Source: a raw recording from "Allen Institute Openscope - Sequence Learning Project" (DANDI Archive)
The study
Head-fixed mice passively watch three 2 s greyscale natural movie clips (A, B, C) while two-photon microscopy images several visual cortical areas; it asks whether neurons come to predict a learned sequence, and whether this is common to several areas.

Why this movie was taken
It is one unselected excerpt of many recordings, from a random-order session after five A-B-C training sessions, 29 min in. Awake female mouse 703102, 149 days old, Cux2-CreERT2;Camk2a-tTA;Ai93(TITL-GCaMP6f); anteromedial visual cortex (AM), 265 µm deep. GCaMP6f in upper-layer excitatory neurons brightens when a cell fires. Left: fluorescence, fixed contrast. Right: same field as dF/F against each pixel's clip median, 0% black to +52% white; flickering speckle is noise. 142 frames, about 0.42 s apart (4 raw frames averaged), 0 to 59.32 s; 1.21 µm pixels. Motion-corrected, cropped, shrunk, smoothed; may be rotated or mirrored. Running speed 0 throughout. Stimuli change every 2 s: C already on at 0 s, then from 0.8 s C C grey B A A C C grey A C grey C A C B A C B grey A B grey B B grey C A grey B (last at 58.9 s). Grey is a blank screen. Brief events are blurred by averaging.

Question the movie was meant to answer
Which cells, if any, change fluorescence, when, and does this relate to the clip or grey screen shown?

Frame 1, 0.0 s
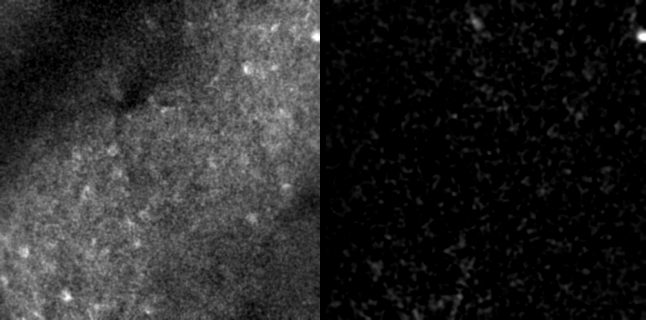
Upper-layer excitatory neurons of area AM, a higher visual area, sit here about 265 µm down in a mesh of their own dendrites and axons. When one fires, voltage-gated channels admit calcium, GCaMP6f binds it and brightens, and the signal fades over several hundred milliseconds as calcium is cleared, so fluorescence is a slow, smoothed trace of spiking. AM neurons receive input from primary visual cortex and other areas, and a given clip would be expected to drive only a small subset. After five days of A-B-C, the random order tests whether activity follows the clip on screen, the learned expectation, or neither.

Clip C is already on and the mouse is still, so running is not driving activity. The population is mostly quiet: scattered small somata stand out from the diffuse glow of the neuropil, but nearly all stay near their own baseline. One cell at the field's edge is clearly active, bright in both fluorescence and dF/F, and a fainter rise near the top may be a second cell or noise. Cells that are bright only in raw fluorescence probably have high resting signal or more indicator. The broad dark bands are probably shadows of overlying blood vessels. One frame cannot link the active cell to C.

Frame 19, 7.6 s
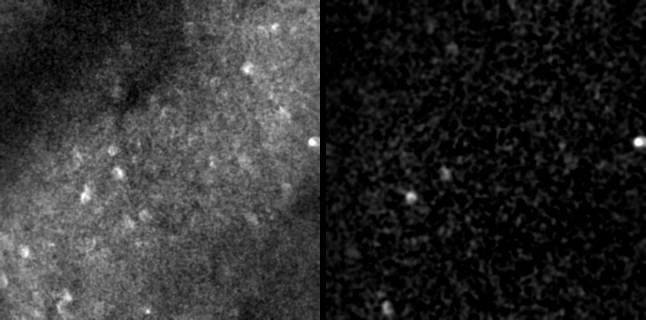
Single AM neurons fire in brief, separate bouts, and one of them may be following clip C. The edge cell active at the start dimmed by 0.4 s and reached baseline as C repeated at 0.8 s, then fired again from 1.3 s, peaked at 1.7 s and was fading by 2.5 s. Both bouts peaked about 1 s into C, yet a third C at 2.8 s left it quiet, so any C response is unreliable.

Five other neurons became active at 2.9 to 3.4 s, just after that third C began. One of them, left of centre, fired moderately, faded, and then was intensely bright from 5.0 to 5.9 s before dimming by 6.3 s, which suggests a burst of spikes followed by calcium clearance. Thin processes lit up with the soma, probably dendrites where back-propagating spikes opened calcium channels. Grey began at 4.8 s, so the burst could be a late C response, a reaction to clip offset or spontaneous firing. A right-of-centre neuron fired late in grey, at 6.7 s, with no clip on screen.

Now, 0.8 s into B, a second edge neuron is bright, with weaker rises in a cell near the burst neuron and one at the bottom. The edge neuron was equally bright in C at 3.4 s, so it is not selective for B.

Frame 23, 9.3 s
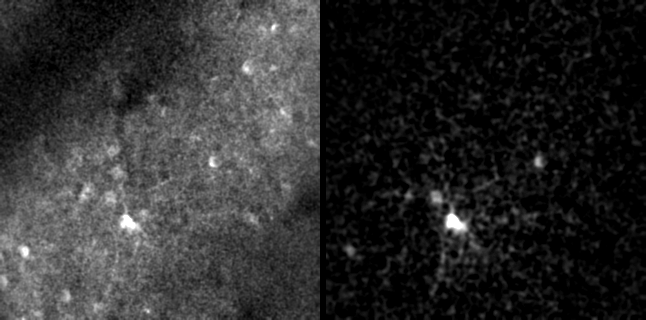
Different AM neurons took turns firing through the rest of B, and a new set became active once A replaced it at 8.8 s. The edge neuron faded to baseline by 8.4 s, while the left-hand cell peaked at 8.0 s and the bottom cell at about 8.4 s. A neuron near the left margin jumped up at 8.4 s, then declined over the next two frames. Staggered peaks like these could mean that cells follow different moments within B, but spontaneous firing could produce the same pattern.

At 9.3 s, about 0.5 s into A, a neuron that was quiet at 8.8 s is very bright, with thin processes extending from it, probably dendrites filled with calcium by a burst. It appears to be distinct from the earlier burst neuron; its lobed shape could hide a second soma. Two other cells rise weakly. The timing fits a response to A's onset, but also B's offset or chance; the repeat of A at 10.8 s is a first test.

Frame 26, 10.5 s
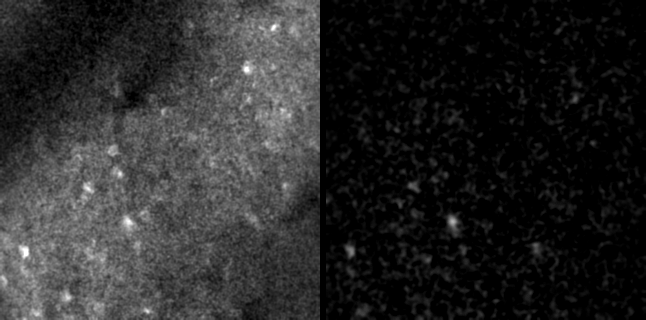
AM's response during the first showing of A is running down: a few neurons fired early in the clip, at slightly different moments, and most are near baseline just before A repeats at 10.8 s. The strong burst neuron was still bright at 9.7 s, then dimmed stepwise to about half its peak by 10.5 s, as expected if spiking slowed or stopped and pumps were clearing its calcium. Its thin processes and side lobe faded before the soma. Thin dendrites generally clear calcium faster because they have more membrane per volume, so the lobe may be a dendrite base, though a second soma remains possible.

The left-margin neuron fired again, peaking at 9.7 s and staying bright at 10.1 s. It appears to be the cell that rose during B at 8.4 s, which argues against strict selectivity for either clip. A central neuron also rose at 9.7 s, 0.9 s into A, as its right-of-centre neighbour, active at 9.3 s, declined. This order could follow A's content or be chance.

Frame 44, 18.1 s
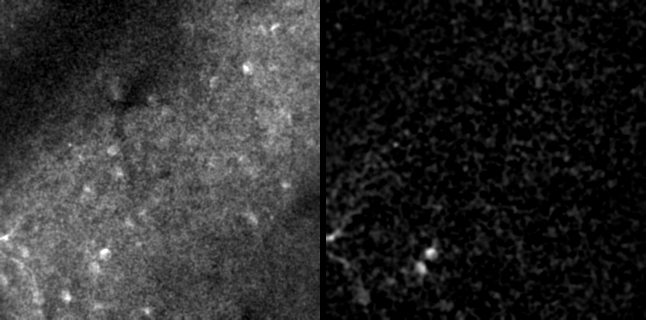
AM gives its first consistent repeat: both neurons of the central pair that rose in the first A fire again in the second. At 11.4 s, 0.6 s into A, the right-of-centre neuron is intense and the central one strongly raised, and the central one has faded by 12.2 s. This fits a response to early A content. The right-of-centre neuron also fired late in C at 14.3 s, so it is not strictly A-selective.

The neuron that burst in the first A was strong again at 11.4 s and flared at 12.6 to 13.5 s, across the switch to C, before clearing by 14.3 s. Its second bout could be late A or C onset.

The upper-right edge cell fired in both Cs, moderately at 13.5 s and intensely from 15.1 to 16.0 s. It is at the position active in C at 0.0 and 1.7 s, so a C response gains support. Activity then fell almost silent around C's offset.

In grey, a lower-left neuron rose first, at 17.2 s, and at 18.1 s the soma just above it is also bright, with branching processes at the left margin, probably calcium-filled dendrites of a neuron outside the field. No pattern is on screen, so spontaneous firing, a delayed offset response or expectation all remain possible.

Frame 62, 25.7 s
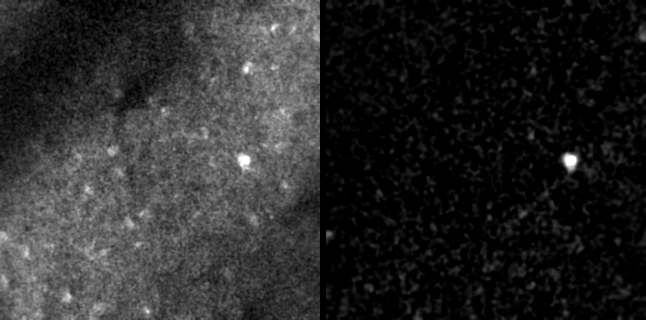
AM's central site fires for a third A in a row. After the left-margin branches cleared by 19.4 s, it rose from 18.9 s and was intense at 19.4 to 19.8 s, 0.6 to 1.0 s into A, then back near baseline by 20.6 s. It had also fired at 9.7 and 11.4 s, in both earlier As, and stayed low in every C and grey between, so a response to early A is now credible. Its right-of-centre partner stayed silent this time.

The upper of the two adjacent somata active at 18.1 s fired at 20.2 s, late in A, and again strongly at 24.0 to 24.4 s, 1.2 to 1.6 s into the next grey. Its partner rose only weakly, so they are not locked together. Because it also fired in A, grey alone does not drive it. A left-hand neuron fired at 23.6 s in the same grey.

A right-hand cell rose late in A and was strongest at 21.5 to 21.9 s in C, spanning both clips. Now, 0.9 s into C, a right-of-centre neuron is intensely active, with a faint process, probably a dendrite. It was silent 1.1 s into the previous C and fired in grey at 6.7 s, arguing against a reliable C response. A weak upper-right edge rise sits at the position of the cell active in earlier Cs.

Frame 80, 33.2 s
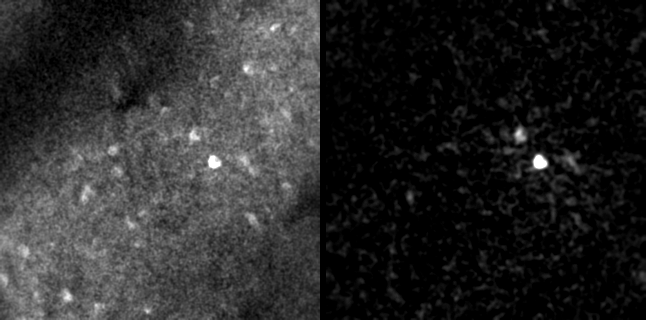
AM answers both showings of A here at the same central site: it rises moderately at 27.3 s, 0.5 s into A, and again now, 0.4 s into A. That makes five of five As, while no other clip or grey has raised it clearly, so a response to early A content is the simplest reading. Its centre shifts by a few micrometres between events, so it may be two touching somata rather than one.

The brighter cell now is its right-of-centre neighbour, at the position active in A at 9.3, 11.4 and 27.8 s. It missed the A at 18.8 s and fired once in C, so it prefers A less strictly. The A onset at 27.3 s also found three other neurons active, two near the bottom and one near the top, which makes shared input from the clip plausible.

A right-hand neuron fired late in C twice, at 26.9 s and from 29.9 to 30.7 s. It had also spanned late A and C near 21.5 s, so late C content may contribute but does not explain every bout. An upper-right neuron was intense early in C at 29.0 s. The left-of-centre burst neuron, weakly raised late in C, became intense at 31.1 s, 0.3 s into B; it had also burst in grey, so it is not clip-specific. At 32.8 s, just as A began, the right-of-centre cell active at 25.7 s flashed briefly.

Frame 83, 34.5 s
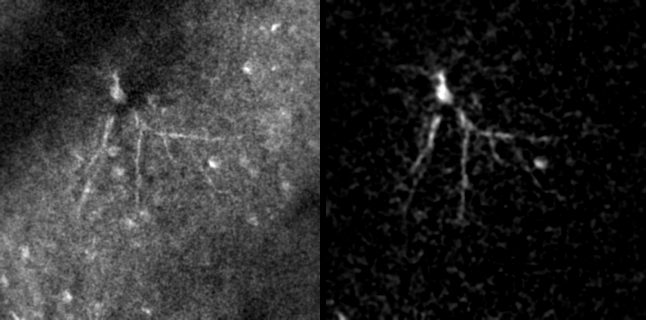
A neuron under the vessel shadow has just fired what is probably a strong burst, late in A (1.7 s in). At 34.1 s it was at baseline; by 34.5 s its cell body and several long branches are bright together. One frame step is too coarse to show where the signal began, but spikes travelling back from the soma and opening calcium channels along the dendrites, as described in mouse layer 2/3 pyramidal cells [PMC8979587], would light the arbor like this, and a dendritic calcium spike could contribute. The gap between body and branches coincides with a dark spot, probably a small vessel masking the dendrite bases. Neighbouring somata stay in place and unchanged, so tissue movement is unlikely. Late A content, anticipation of a next clip or spontaneous firing could each explain this single event.

The right-of-centre A neuron stayed intensely bright at 33.7 s and dimmed from 34.1 s to about half by 34.5 s, so its strongest firing came early in A. The central site faded sooner, clearing by 34.1 s.

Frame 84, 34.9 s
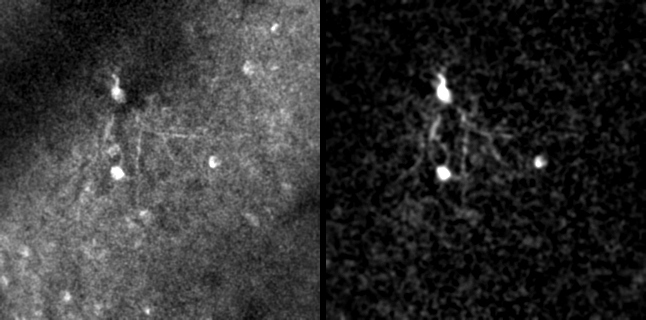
As A gives way to C, the shadowed neuron's soma keeps gaining calcium while its dendrites begin to lose it. The soma is brighter than at 34.5 s, whereas most branches have dimmed somewhat. Thin dendrites clear calcium quickly, and the larger soma, slower to fill and empty, can keep gaining signal, probably with some continued spiking.

A neuron below it, close to baseline one frame ago, is now intensely active. It sits where the left-of-centre neuron burst at 5.0 and 31.1 s. Two thin processes now rise from it along the same paths that lit at 5.0 s, so these are its own dendrites, crossing the shadowed cell's arbor, and they explain why the branch pattern looks different from one frame to the next. The right-of-centre A neuron, already raised, has brightened again, so it fires a second time late in A or at the switch.

Firing so close together could reflect shared input from late A or from C, on since 34.8 s, or chance; this is too early to credit C with confidence. The lower neuron has now burst in grey, at B onset and at C onset, which argues against a single preferred clip.

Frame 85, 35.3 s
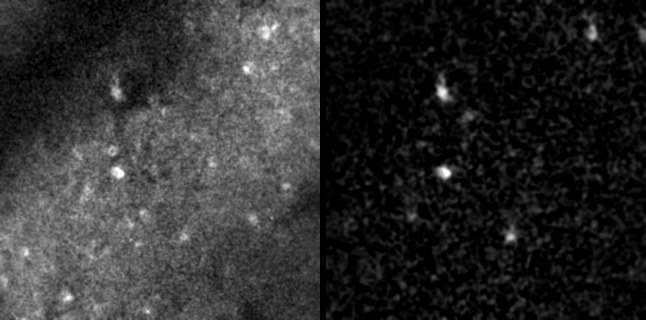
AM's cluster of activity around the switch to C is breaking up, and different neurons are rising 0.5 s into the clip. The shadowed neuron's soma and upper process have dimmed and its long branches are almost gone, as expected if firing slowed and thin dendrites cleared calcium first. The neuron below it dimmed less, so it may still be firing, but its own two dendrites have already cleared. The right-of-centre A neuron fell from intense to near baseline in one step, which GCaMP6f allows after a brief burst; the surrounding tissue is as sharp as before, so the fall is probably real clearance rather than a change of focus.

A lower neuron right of centre, an upper-right neuron and the cell at the upper-right edge are now moderately raised. The edge cell is at the position that fired in C at 0.0, 1.7, 13.5, 15.1 and 25.7 s and never clearly outside C, so this is a further, weaker C event and strengthens the case for a C response. The upper-right neuron lies close to one active in C at 29.0 s, but whether it is the same cell is uncertain.

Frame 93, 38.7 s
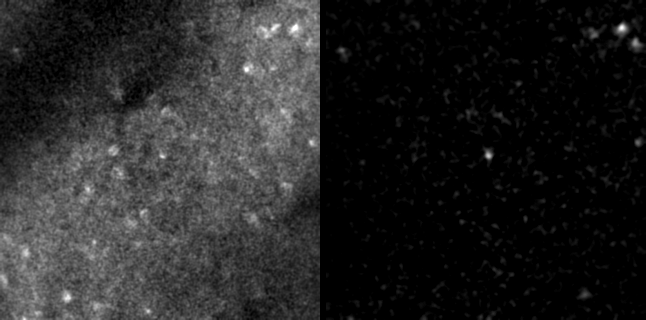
AM's burst around the switch to C subsides, a near-silent late C follows, and a new group of neurons fires late in B. The shadowed neuron and the lower right-of-centre cell were still raised at 35.8 s but close to baseline by 36.6 s, consistent with spiking stopping and calcium being cleared. At 37.0 s, just 0.2 s into B, another neuron in the vessel shadow rose; it had halved by 37.4 s, recovered slightly at 37.9 s and then cleared, so it probably fired more than once.

The strongest activity built from 37.9 s, when a bottom-edge neuron was intense, to 38.3 s, 1.5 s into B, when an upper-right neuron, one near the centre, a right-edge one and a lower-right one were also bright. Shared late-B input could explain this, as could chance. The right-edge cell is at the position that fired in B at 7.6 s, but it also fired in C at 3.4 s and missed the B at 30.8 s. The near-central cell is not the A site, which stays quiet. Now, just before grey, the upper-right cell is much dimmer and the near-central one fading, while two neurons farther toward the upper-right edge have risen.

The upper-right cell appears to be the one raised in C at 35.3 s, so it is not specific to B or C.

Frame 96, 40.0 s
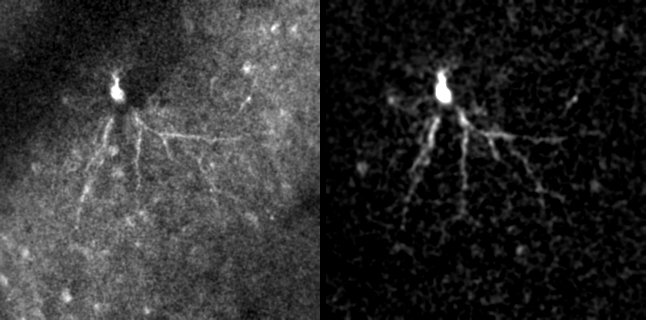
The neuron under the vessel shadow fires again, probably in a strong burst, this time 1.2 s into grey with no clip on screen. Its soma and upper process were faintly raised at 39.5 s. By 40.0 s the soma is intensely bright and calcium fills long, branching dendrites, consistent with a few early spikes before a burst that invaded the arbor. The branches converge on the dark spot beside the soma, supporting my earlier view that a small vessel masks their bases. Surrounding somata mostly hold their positions, so focus drift alone cannot explain so large a change.

This neuron also lit up late in A at 34.5 s, so A is not required for it to fire. Grey follows B here, so B offset or an expected C remains possible, as does spontaneous bursting.

Elsewhere, the central neuron active in late B had cleared by 39.1 s, and an upper-right edge neuron, raised through 39.5 s, is now near baseline. A small spot farther right at 39.5 s now extends along a thin process, perhaps another cell's dendrite.

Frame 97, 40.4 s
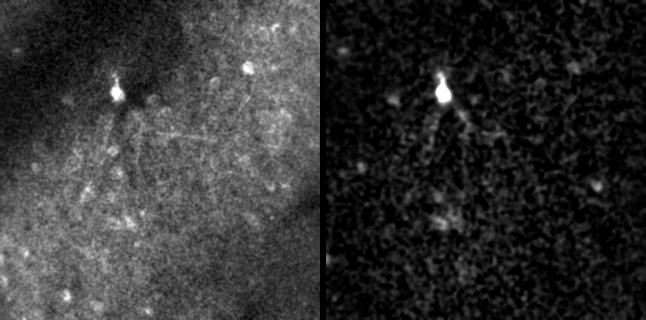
The shadowed neuron's burst is probably ending: its dendrites are losing calcium signal while its soma stays intensely bright, 1.6 s into grey. The far branches have faded to about a third within one frame, leaving faint stretches nearest the cell body and part of the sideways branch, and the upper process has dimmed. Thin dendrites clear calcium quickly, while the larger soma empties slowly or is kept up by a few more spikes. Somata elsewhere hold their positions and sharpness, so calcium clearance explains the branch loss better than a change of focus.

Other neurons rise modestly with no clip on screen. The resting-bright upper-right soma is brighter than its usual level, which reads as weak firing of that cell. A right-hand neuron, one in the shadow near the upper-left edge and a diffuse lower patch also rise; the patch covers the site of the neuron that burst in A at 9.3 s and may include a neighbour. These could be spontaneous firing during grey; A has not yet started.

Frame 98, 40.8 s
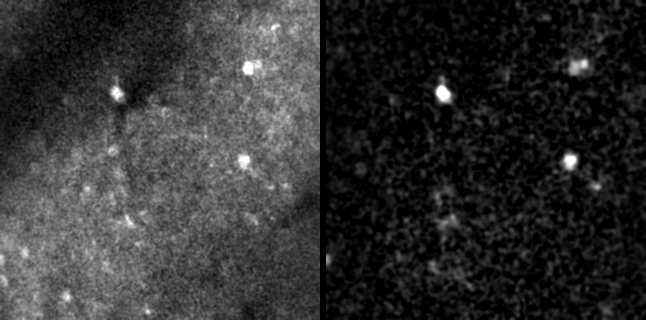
A right-of-centre neuron fires just as grey gives way to A. It was near baseline at 40.4 s and is now intensely bright in its soma, so a short burst of spikes probably loaded it with calcium. It is not newly recruited: the same position was intense in C at 25.7 s, in late grey at 6.7 s, and at 32.8 s, exactly as another A began. A is only just starting at 40.8 s, and averaging blurs the boundary, so late-grey firing, anticipation of a clip or a very fast A response cannot be separated, and its earlier firing in C and grey argues against a pure A response. Near the upper-right edge, a small cell beside the resting-bright soma rises, and that soma, already raised a frame earlier, brightens further; shared input is possible.

The shadowed neuron is still clearing calcium: its soma remains strong but dimmer, its upper process has lost most of its signal and its branches are nearly gone. The weak rise near the upper-left edge has largely faded.

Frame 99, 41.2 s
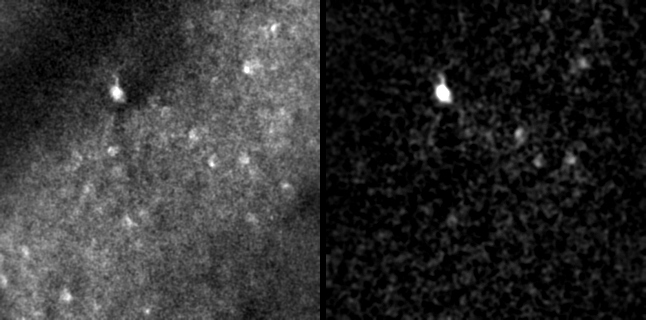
AM's A-preferring pair begins to respond again, 0.4 s into the clip. The central site, raised early in all five previous As, rises for a sixth time, and its right-of-centre neighbour rises with it, as it did in four of those five. Other clips and grey have not raised the central site clearly, so a response to early A is well supported within this recording.

The shadowed neuron has probably fired again rather than simply continuing to clear calcium. Its soma is slightly brighter than at 40.8 s, and the upper process, which had lost most of its signal, is lit again. The far branches stay almost dark, so any renewed firing was probably weaker than the 40.0 s burst. This activity now runs from grey into A, so it follows neither one alone.

The neuron that was intense at the switch has dropped by half in one step, and the upper-right pair has faded too. GCaMP6f can decay this quickly after a brief burst, so these cells probably fired around the switch and did not sustain a response to A.

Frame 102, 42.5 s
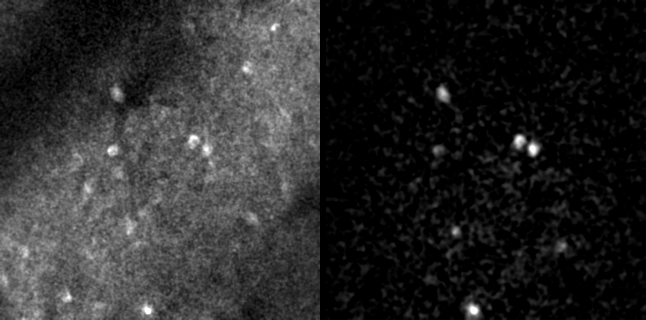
AM's central site has now fired in all six showings of A, this time strongly. Its modest rise at 41.2 s became intense at 41.7 s, 0.9 s into A, with thin processes, probably dendrites, that had gone by 42.1 s. The soma stayed bright through 42.1 s, then dimmed, so firing probably slowed or stopped. The right-of-centre neighbour peaked with it at 41.7 s and has faded. The size of the central response varies from one A to the next, and so does its peak, from about 0.4 to 1 s after onset, so it is reliable in occurrence but not in strength.

As it dims, a soma touching it becomes active at 42.5 s. This is a third cell, distinct from the right-of-centre neighbour, and it was quiet in earlier As. A bottom neuron also rises strongly, 1.7 s into A, so late A activity involves other cells, and a few weaker rises appear on the left.

The shadowed neuron clears calcium steadily, losing its upper process before its soma, with no sign of renewed firing.

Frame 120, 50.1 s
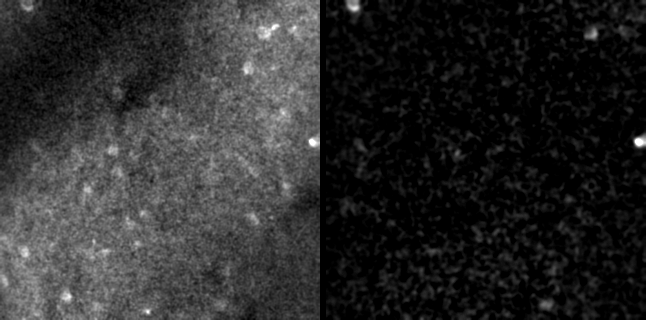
AM is quiet early in B, fires in a single brief pair, then a recurring group of neurons hints at a B-related response. By 43.8 s the central cells and bottom neuron have almost cleared. At 44.2 s, 1.4 s into B, two neighbouring right-of-centre neurons flash strongly and are nearly gone one frame later. Few cells are raised at 45.0 s, and from 46.3 to 47.1 s, in grey, a left-margin and a lower neuron stand out.

With B back, an upper-right neuron is strongly active from 47.5 to 48.4 s and much dimmer at 48.8 s, when two cells nearer the corner are bright, 1.9 s into B. In repeated B, a right-edge neuron, moderate at 47.5 s, is intense from 49.6 s, as is the upper soma of the adjacent pair that fired in grey. Now, 1.3 s in, the upper-right neuron is weakly raised again, and a ring-shaped soma at the upper-left edge, its nucleus probably excluding indicator, is active.

The same upper-right, corner and right-edge positions fired late in B near 38.3 s, so some may favour B, and the corner cells have twice peaked as B ended. However, the group was silent in the Bs at 30.8 and 42.8 s, and the upper-right and right-edge cells also fired in C, so any response is unreliable and not exclusive.

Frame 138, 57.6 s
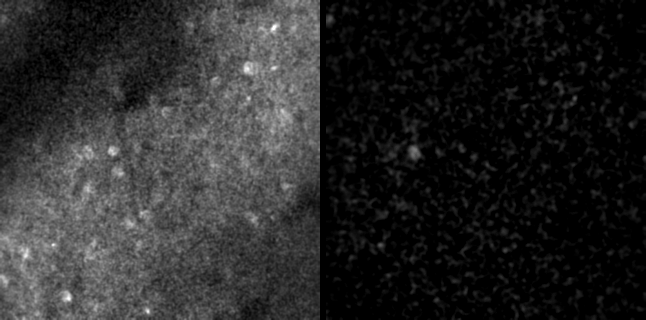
AM's two most clip-linked sites both answer again. The upper-right edge cell was active from 53.4 s and intense at 53.9 s, 1.0 s into C. It has now fired in seven of ten Cs, weakly in two of those, always at the same edge position and never clearly in any other clip or grey. The central site then rose at 55.1 s and peaked at 55.5 s, 0.6 s into A, clearing by 56.4 s. That is its seventh response in seven As, whichever stimulus came before. Its right-of-centre neighbour stayed silent, as it did in one earlier A, so the two cells can be driven apart.

Before this, the late-B group shut down as grey arrived: by 51.3 s the upper-left and upper-right cells had cleared their calcium and the right-edge neuron left only a thin residue. Grey was not empty, since the upper soma of the adjacent pair fired at 51.7 s, as it had in two earlier greys, and a small right-hand cell rose with it. This grey followed B rather than C, so C's offset is not required. Late grey was almost silent at 52.6 s.

Now, 0.8 s into grey, only a left-of-centre soma is weakly raised, perhaps firing spontaneously.

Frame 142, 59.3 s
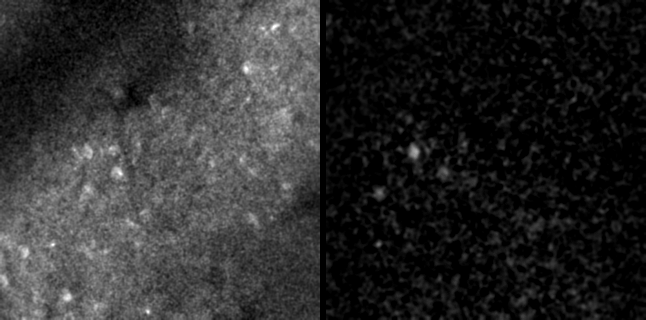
One left-of-centre neuron turned the weak rise I noted at 57.6 s into a strong bout of firing during late grey. Its soma brightened at 58.1 s, became intense at 58.5 s, and stayed so at 58.9 s, around B's onset. This stepwise rise suggests repeated spikes adding calcium faster than it was cleared. By 59.3 s it had dropped sharply, so firing probably slowed or stopped. Because the rise began before B, B cannot have started it; spontaneous firing or anticipation remains possible.

A short process to the lower left brightened from 58.1 to 58.9 s, then faded, perhaps a dendrite or axon of another cell. The same process lit late in two earlier greys, near 6.7 and 24.4 s.

Across the clip, AM fired sparsely in brief bouts, during grey as well as movies. Against that background, a central site fired early in every A and an upper-right edge cell fired in most Cs, each quiet otherwise. These are good evidence of clip-linked responses in a few cells; most others show no consistent tuning here, and sequence prediction remains unproven.

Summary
Excitatory neurons in AM integrate visual, local and internal input. Spikes admit calcium, GCaMP6f brightens, and the signal fades over several hundred milliseconds. The mouse stayed still, so running did not drive these events. Activity was sparse: single neurons or small groups fired briefly, then returned to baseline, in grey as well as in clips. A central site, one soma or two touching ones, fired early in each of the seven showings of A, often with a right-of-centre neighbour. An upper-right edge cell fired in seven of ten Cs. A left-of-centre neuron burst in grey at 5.0 s, at B onset at 31.1 s and at C onset at 34.9 s. A neuron in the vessel shadow lit its soma and branches late in A at 34.5 s and in grey at 40.0 s. Late-B groups fired near 38.3 and 47.5 to 50.1 s, and a left-of-centre neuron fired through late grey from 58.1 s, fading by 59.3 s.

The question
Yes for a few cells, no for most. The central site rose at 9.7, 11.4, 19.4, 27.3, 33.2, 41.2 and 55.1 s, reaching at least 22% dF/F in every A and no more than 12% in the other 24 presentations. Its neighbour fired in five of seven As, but also in C at 14.3 s and at the switch to C at 34.9 s. The edge cell rose in C at 0.0, 1.7, 13.5, 15.1, 25.7, 35.3 and 53.9 s, weakly at 25.7 and 35.3 s, and never above 6% outside C. These links are stronger than expected from shuffled clip labels, even allowing for the 57 sites compared. The same central site also favoured A in two other sessions of this mouse; the edge cell lay outside one field and at the limit of the other, so it was not tested. Right-edge and upper-right cells favoured B only unreliably, missing the Bs at 30.8 and 42.8 s. In other work with spike recordings, nearly all AM and PM neurons were tuned to parts of a movie [PMC10619982], so more repeats would probably reveal more tuned cells. Firing in grey (6.7, 18.1, 24.4, 40.0, 58.5 s) shows that clips are not required. Sequence prediction remains unproven.

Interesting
1. The central A response depended on what came before. It was largest when A followed grey (19.4 and 41.7 s) and comparatively weak when A followed C (27.3 and 55.5 s), the trained order; another random session of this mouse showed the same tendency. Adaptation to preceding clips or reduced response to an expected A could explain it. Confidence is low, with four C-to-A cases in all. Many A showings after each stimulus, in trained and untrained mice, would test it.

2. The shadowed neuron's arbor lit with its soma at 34.5 and 40.0 s, and the branches faded first. Bursts may spread calcium into dendrites through back-propagating or dendritic spikes. Confidence is fairly high for strong firing and faster dendritic clearance, since surrounding tissue kept its focus; the site of initiation is unknown. Faster volumetric imaging would show it.

3. The upper of two adjacent somata fired in three greys (18.1, 24.4 and 51.7 s), after C twice and after B once, but also in A at 20.2 s and B at 49.6 s. This looks more like spontaneous firing than an offset or expectation signal; confidence is low. Many greys after each clip, with variable durations and pupil tracking, would test it.

